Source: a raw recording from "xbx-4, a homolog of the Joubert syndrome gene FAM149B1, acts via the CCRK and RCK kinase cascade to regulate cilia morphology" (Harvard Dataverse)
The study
XBX-4 is the worm homolog of FAM149B1, a Joubert syndrome protein. The authors filmed GFP-tagged XBX-4 in sensory cilia of live worms, wild type or mutant for dyf-18 (the CCRK kinase), and used movies to make kymographs and measure particle velocities.

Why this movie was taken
It is one of many recordings made to look for and measure particle movement in AWA, amphid and phasmid cilia. All deposited recordings are included, even those filed as not moving or discarded, so movement should not be assumed. This is a wild-type head, imaged at the cilia of the AWA olfactory neuron. Grey is XBX-4::GFP from a gpa-4-derived AWA promoter (inferred from the file name); dendrites and tissue autofluorescence may also appear. Single plane, one channel (488 nm), 64 frames about 0.3 s apart, 0 to 18.9 s; 512 x 512 px, 0.133 µm per pixel. No stimulus is recorded; age, immobilisation and orientation are unknown. Smoothed, fixed contrast with gamma 0.56, no bleach correction; the brightest spots may clip. The stack was probably motion-aligned, so shifting black edges, jumps or rotations may be artefacts.

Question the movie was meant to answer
Where is XBX-4::GFP in wild-type AWA cilia, and does any of the signal move along them; if so, in which direction and how fast?

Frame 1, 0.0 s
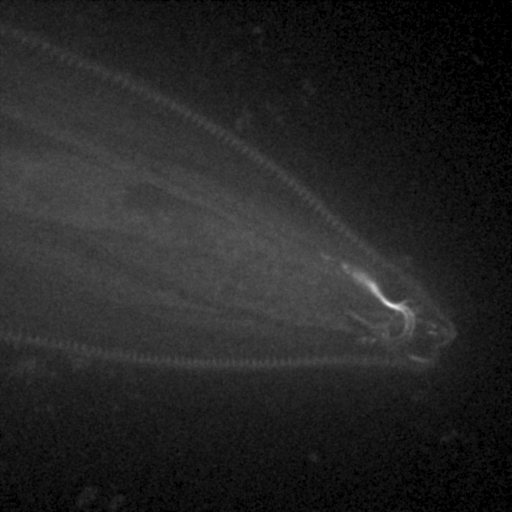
AWA is a paired olfactory neuron that detects volatile odorants such as diacetyl. Each cell sends a dendrite forward to the nose, where it ends in a cilium that, from other work, sits in the pocket of the amphid sheath glia and splits into fine branches, enlarging the membrane that carries odorant receptors. Kinesin-2 and dynein move intraflagellar transport (IFT) trains along its microtubules, outward and back, typically at around a micron per second or somewhat less. DYF-18/CCRK belongs to a kinase pathway that tunes this traffic. The recording asks whether XBX-4 rides such trains, diffuses, or stays bound to a ciliary structure.

Here XBX-4::GFP is strongly enriched in one neuron's ending: a thick shaft, several microns long, narrows toward the nose and then divides into thin, curved branches. The shaft probably includes the ciliary base and proximal cilium, although without a transition-zone marker its boundary with the dendrite is uncertain. Fainter filaments nearby may be further branches or the partner AWA cilium, partly out of focus. The ridged cuticle and diffuse head tissue are probably mostly autofluorescence. XBX-4 therefore reaches both shaft and branches, but its brightness could reflect thickness and overlap as well as concentration, and a single frame cannot show transport.

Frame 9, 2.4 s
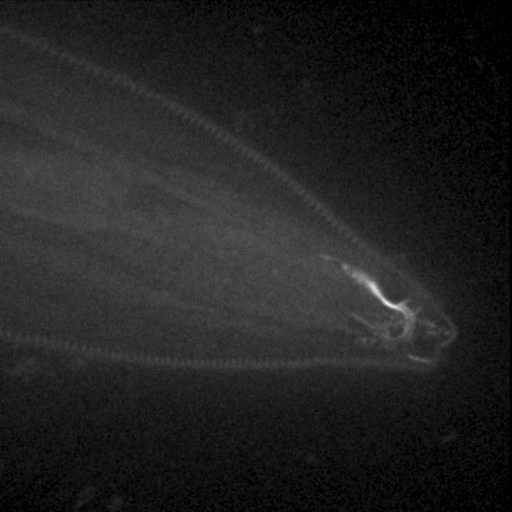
The XBX-4::GFP pattern in AWA holds steady over these 2.4 s, as expected if much of the protein is bound to a lasting ciliary structure or exchanges without changing its overall distribution. The lumpy rear part of the shaft, the brighter neck and the bend where branches begin all keep their places. A train at about 1 µm/s would have covered roughly a quarter of the shaft, yet no discrete spot can be followed along shaft or branches. That does not exclude IFT: a few moving particles could be hidden by the bright standing pool, and only a kymograph would separate them.

The fine branches do look different, with a closed loop and short spurs near the bend now clearer. The nose outline sharpens and the deeper head tissue changes too, so the head probably shifted slightly through the focal plane; this is not evidence of branch growth or XBX-4 entering new branches.

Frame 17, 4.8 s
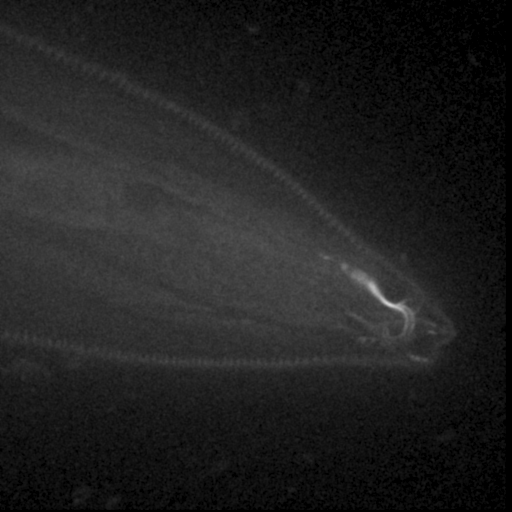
AWA's ending keeps its stable XBX-4::GFP layout, with the signal still concentrated in the shaft and continuing around the bend into the curved branches. This fits a large pool that is bound to the cilium or exchanging evenly. The middle of the shaft does dim by about a quarter between 3.3 and 4.5 s, but the branches show no matching gain, so XBX-4 probably did not move into them. No spot can be followed by eye, although a train at 1 µm/s would have travelled about 2.4 µm. A kymograph shows only faint outward-slanting streaks in the front shaft, near 1 µm/s and a few percent of the local signal. They overlap the dimming, so they are at most a hint of IFT. The small bead and faint streak behind the shaft stay put relative to it, so they are more likely fixed accumulations or part of the distal dendrite than cargo in transit.

The branch arc beyond the bend becomes clearer, with nearly parallel strands, while the neighbouring filaments and inner loop fade. XBX-4 moving between branches could do this, but the nose edge softens and the shaft dims as well, so a slight change in focus or head tilt is more likely. The "closed loop" noted earlier may therefore be separate branches overlapping at different depths.

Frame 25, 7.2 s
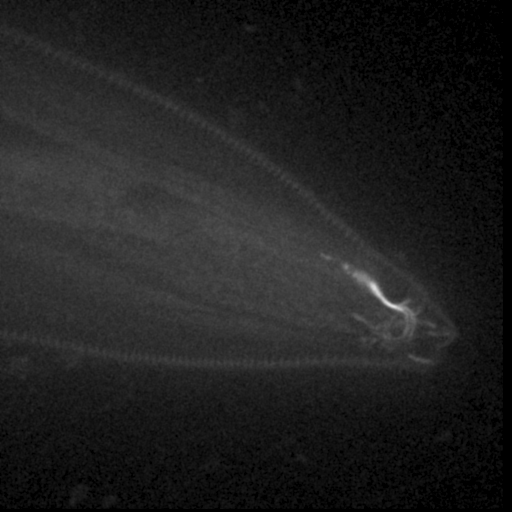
AWA keeps most of its XBX-4::GFP in the same shaft and bend, so the large pool still looks bound or evenly exchanging over 7 s. The rear of the shaft now looks more beaded, but its lumps and the small bead behind it hold their positions. No spot can be followed along the shaft or into the branches, so this interval gives no direction or speed for transport.

The fine branches are again easier to see: the inner loop, the spurs at the bend and the neighbouring filaments return in much the same places as before. This strengthens the focus or tilt explanation, because lasting branches moving in and out of the plane would reappear where they were, whereas regrowth or coordinated refilling with XBX-4 within seconds is unlikely. The short strands near the nose edge sharpen too, consistent with a shared focal shift. Whether the loop is one curved branch or several overlapping ones remains unresolved.

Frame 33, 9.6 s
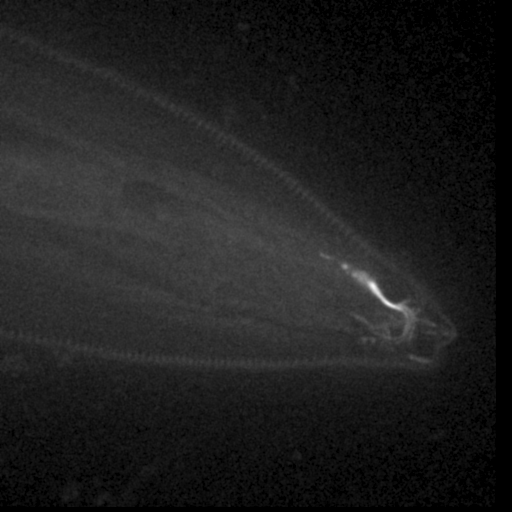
AWA's shaft brightens in the middle while its narrow neck dims, but XBX-4::GFP probably did not move between them. The mid-shaft gains at least a quarter between 7.2 and 7.8 s, with its brightest part starting to clip, while the neck about 3 µm ahead loses about a tenth. Carrying protein that far back in 0.6 s would need about 5 µm/s, faster than IFT, and no bright front passes between them. By 9.6 s both changes have partly reversed. A slight head tilt, bringing the rear of the shaft toward the focal plane, explains this better.

Over 9.6 s, a train moving steadily at 1 µm/s would cover nearly 10 µm, roughly the visible shaft length, yet the bead stays beside the shaft's rear end. It stands out more clearly here, but in the same place. That makes it a poor candidate for continuously moving cargo; it could be protein held near the ciliary base or a swelling of the distal dendrite, which this single label cannot separate.

The parallel strands in the branch arc blur together, and the inner loop is clearest near 8 s before softening, with the notch at the nose, probably the mouth opening between the lips, clearest then too. This again suggests small focal shifts rather than XBX-4 leaving the branches. No directional movement can be followed, although weak transport within the bright pool remains possible.

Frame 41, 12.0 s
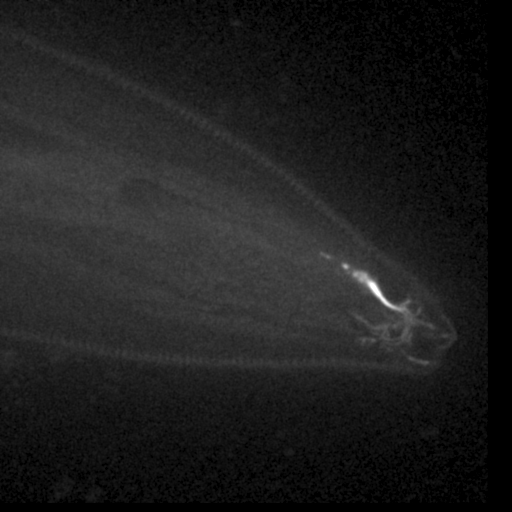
AWA's shaft brightens while its neck and branch arc dim, yet the branched ending keeps its earlier layout, so the head is probably tilting through the focal plane rather than the neuron moving its XBX-4::GFP. From 9.6 to 12.0 s the mid-shaft gains at least a quarter, with its core clipping, and the neck and arc lose about a fifth. Bleaching cannot do this, since it dims everything, and the head tissue fades by only a few percent. XBX-4 drawn back from the branches could, but the lumps at the shaft's rear sharpen at the same time, and the cuticle ridges blur toward 12 s. A tilt that brings the shaft's rear into focus and carries the bend out of it accounts for all of these.

The inner loop, the spurs at the bend and the neighbouring filaments are clear again from about 10 s, flickering from frame to frame and well defined at 12 s. They return in their old places, which fits a lasting tree of ciliary branches. The bead and the rear streak look crisper but stay where they were, with no spot passing between them.

A strand now appears to run from the bend toward the nose, so some short strands near the tip are probably AWA branches, though overlap could mimic the connection. Transport direction and speed remain unmeasured, and weak IFT is still possible.

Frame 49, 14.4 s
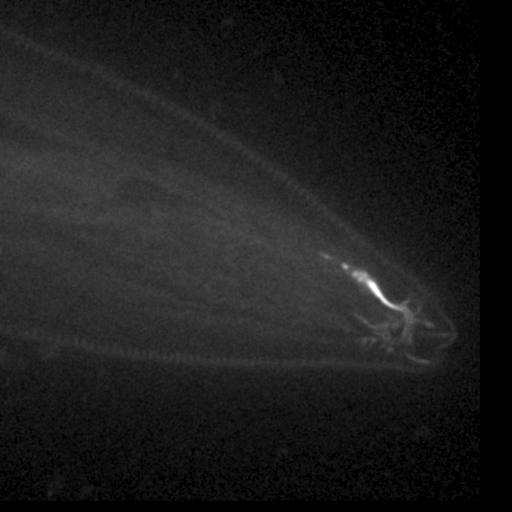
The worm's head is probably creeping forward and tilting slightly, while AWA's ending keeps its XBX-4::GFP in place. Specks outside the animal slide back past the head by about 1 µm over 2.4 s, roughly 0.4 to 0.5 µm/s and gradually, while image alignment holds the cilium still. That is close to a slow IFT speed, so uncorrected body movement could pass for transport along the cilium.

Relative to the cilium itself, the shaft's lumps, the bead and the rear streak do not travel, again fitting a bound or evenly exchanging pool. The inner loop loses its outline and breaks into shorter pieces as the notch at the nose becomes clearer. This favours overlapping branches at different depths over one closed loop, and tilt over XBX-4 leaving them. The strand from the bend toward the nose also looks less continuous, so that connection remains uncertain. No outward or inward particle can be followed.

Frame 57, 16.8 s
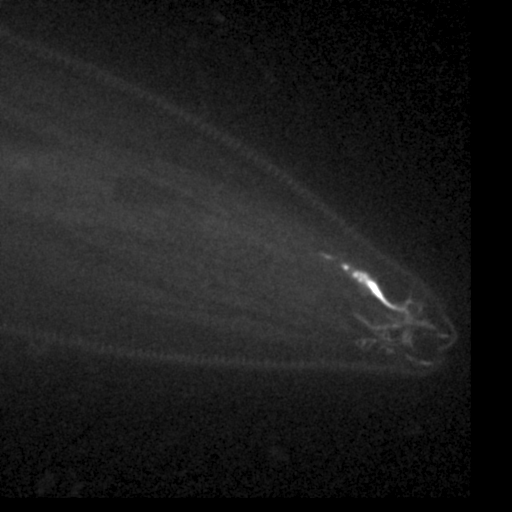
AWA's branch tree swings briefly back through an earlier focal layer and then turns toward a new one, while its XBX-4::GFP probably stays where it is. At 15.0 s the mid-shaft suddenly dims by about 15% and the neck brightens by about a fifth, the branches blur, and by 15.6 s all of this has reversed. A change that comes and goes within 0.6 s is too fast for IFT near 1 µm/s to empty and refill the shaft, so this is strong support for head tilt or focus as the cause of the shifting brightness. From 15.6 to 16.8 s the neck then loses another quarter while the mid-shaft brightens.

A long strand stands out from about 15.6 s, running some 11 µm from the filaments on the far side of the branch arc, across the arc, and on toward the nose. Parts of it were already visible just before the blur at 15.0 s, so it is an existing branch returning to focus rather than growth or filling. The spurs at the bend also curve into a small ring, which could be one looping branch or two overlapping ones. The earlier idea that the noseward strand arises from the bend now looks less secure: it may simply cross there, and could even belong to the partner AWA.

Outside specks slide back about another 1 µm, so the head is probably still creeping forward. The shaft's lumps, the bead and the rear streak hold their places, again fitting a bound or evenly exchanging pool, with no followable IFT particle.

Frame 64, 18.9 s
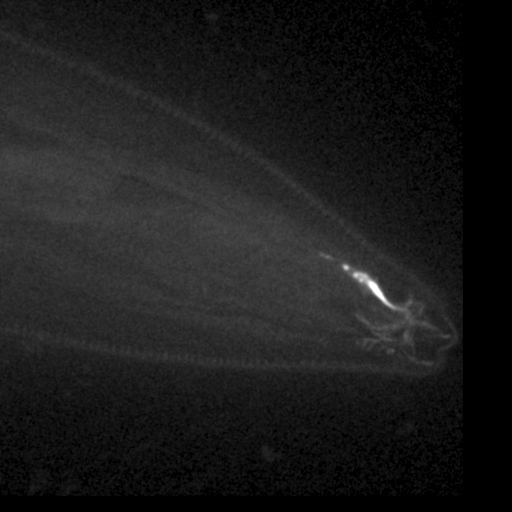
AWA's branches now appear to radiate from a hub just beyond the bend, while XBX-4::GFP keeps its place in the shaft and its brightness there holds level. From about 18.0 s the bend runs more continuously into the crossing, where the noseward strand, the far filaments and a short cross-strand meet. This makes an AWA origin for the noseward strand more plausible again, though overlap with the partner cilium remains possible. The small ring at the bend is still nearly closed at 18.0 s and opens only toward the last frame, flickering too fast for remodelling, so whether it is one looping branch or several overlapping ones is unresolved.

Outside specks slide back another 1 µm or so, matching the shift of the alignment border, which supports the head itself creeping forward.

Over 18.9 s, XBX-4 occupies AWA's shaft and branches, mostly as a lasting pool that is bound or evenly exchanging. The rear lumps and bead never travel. A kymograph shows no clear track in the rear shaft or the branch arc, where a train adding about a fifth of the local signal should have shown. In the front shaft, faint outward slants near 1 µm/s appear at about 2.4 to 5 s and again after 15 s, but they accompany shifts in focus, and the later ones border the clipped core. Direction and speed therefore stay unestablished, and weak IFT within the bright shaft is not excluded.

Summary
AWA senses volatile odorants through a branched cilium at the nose. In other work, kinesin-2 and dynein move IFT trains along ciliary microtubules. Here XBX-4::GFP fills a shaft roughly 9 µm long, which probably includes the ciliary base, and continues at lower signal into branches beyond the bend. That layout lasts all 18.9 s, so most of the XBX-4 is probably bound or exchanging evenly.

The shaft's lumps, the bead behind it and the rear streak sharpen from about 8 s but never travel. The mid-shaft brightens by at least two thirds over the movie, while the neck falls by half and the branch arc by over a third, more than bleaching of the head tissue explains. The arc gives way gradually to a radiating hub at 18.9 s. Head tilt or a focal change explains this better than remodelling: at 15.0 s the pattern swings back toward its earlier state and returns within 0.6 s.

Specks outside the animal slide back 6 to 7 µm in total, at about 0.2 µm/s before 9.6 s and near 0.5 µm/s later. The head therefore probably crept forward while alignment held the cilium still.

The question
This movie answers the question partly. Location is fairly clear: XBX-4::GFP is strongest in the AWA shaft (every frame shown) and also reaches the branches (clearest at 0.0, 4.8 and 18.9 s). The boundary between dendrite and cilium is unmarked, and some filaments may belong to the partner AWA.

Movement is not established. No particle can be followed by eye, and a kymograph shows no clear track in the rear shaft or branch arc, where a train adding about a fifth of the local signal should have appeared. In the front shaft, faint outward slants near 1 µm/s, only a few percent of the signal, appear at about 2.4 to 5 s and after 15 s. They coincide with focal shifts, so no direction or speed can be claimed. A dyf-18 mutant recording from the same deposit, treated the same way, shows unmistakable outward tracks near 0.7 µm/s, so XBX-4 can move in AWA. Here the mid-shaft clips from about 8 s, which could hide weak trains.

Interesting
1. The XBX-4 bead and lumps at the shaft's rear stay fixed. They could be protein held near the ciliary base, vesicles or dendritic swellings. Their persistence is fairly certain, their identity is not. Transition-zone and membrane markers would place them, and photobleaching them would show whether their XBX-4 exchanges.

2. The mid-shaft brightens while the neck and branch arc dim, although bleaching should dim all three. XBX-4 could be shifting rearward, but tilt is much more likely, since the rear beads sharpen too and the 15.0 s reversal is too quick for transport. Fast volume imaging with a co-expressed ciliary membrane marker would separate these.

3. Strands radiate from a hub beyond the bend, some toward the nose and some running back. One AWA may spread receptor membrane in several directions, or two cilia may overlap. I am moderately confident of a branched ending and unsure of the hub. Z-stacks of worms labelled in only one AWA would resolve it.

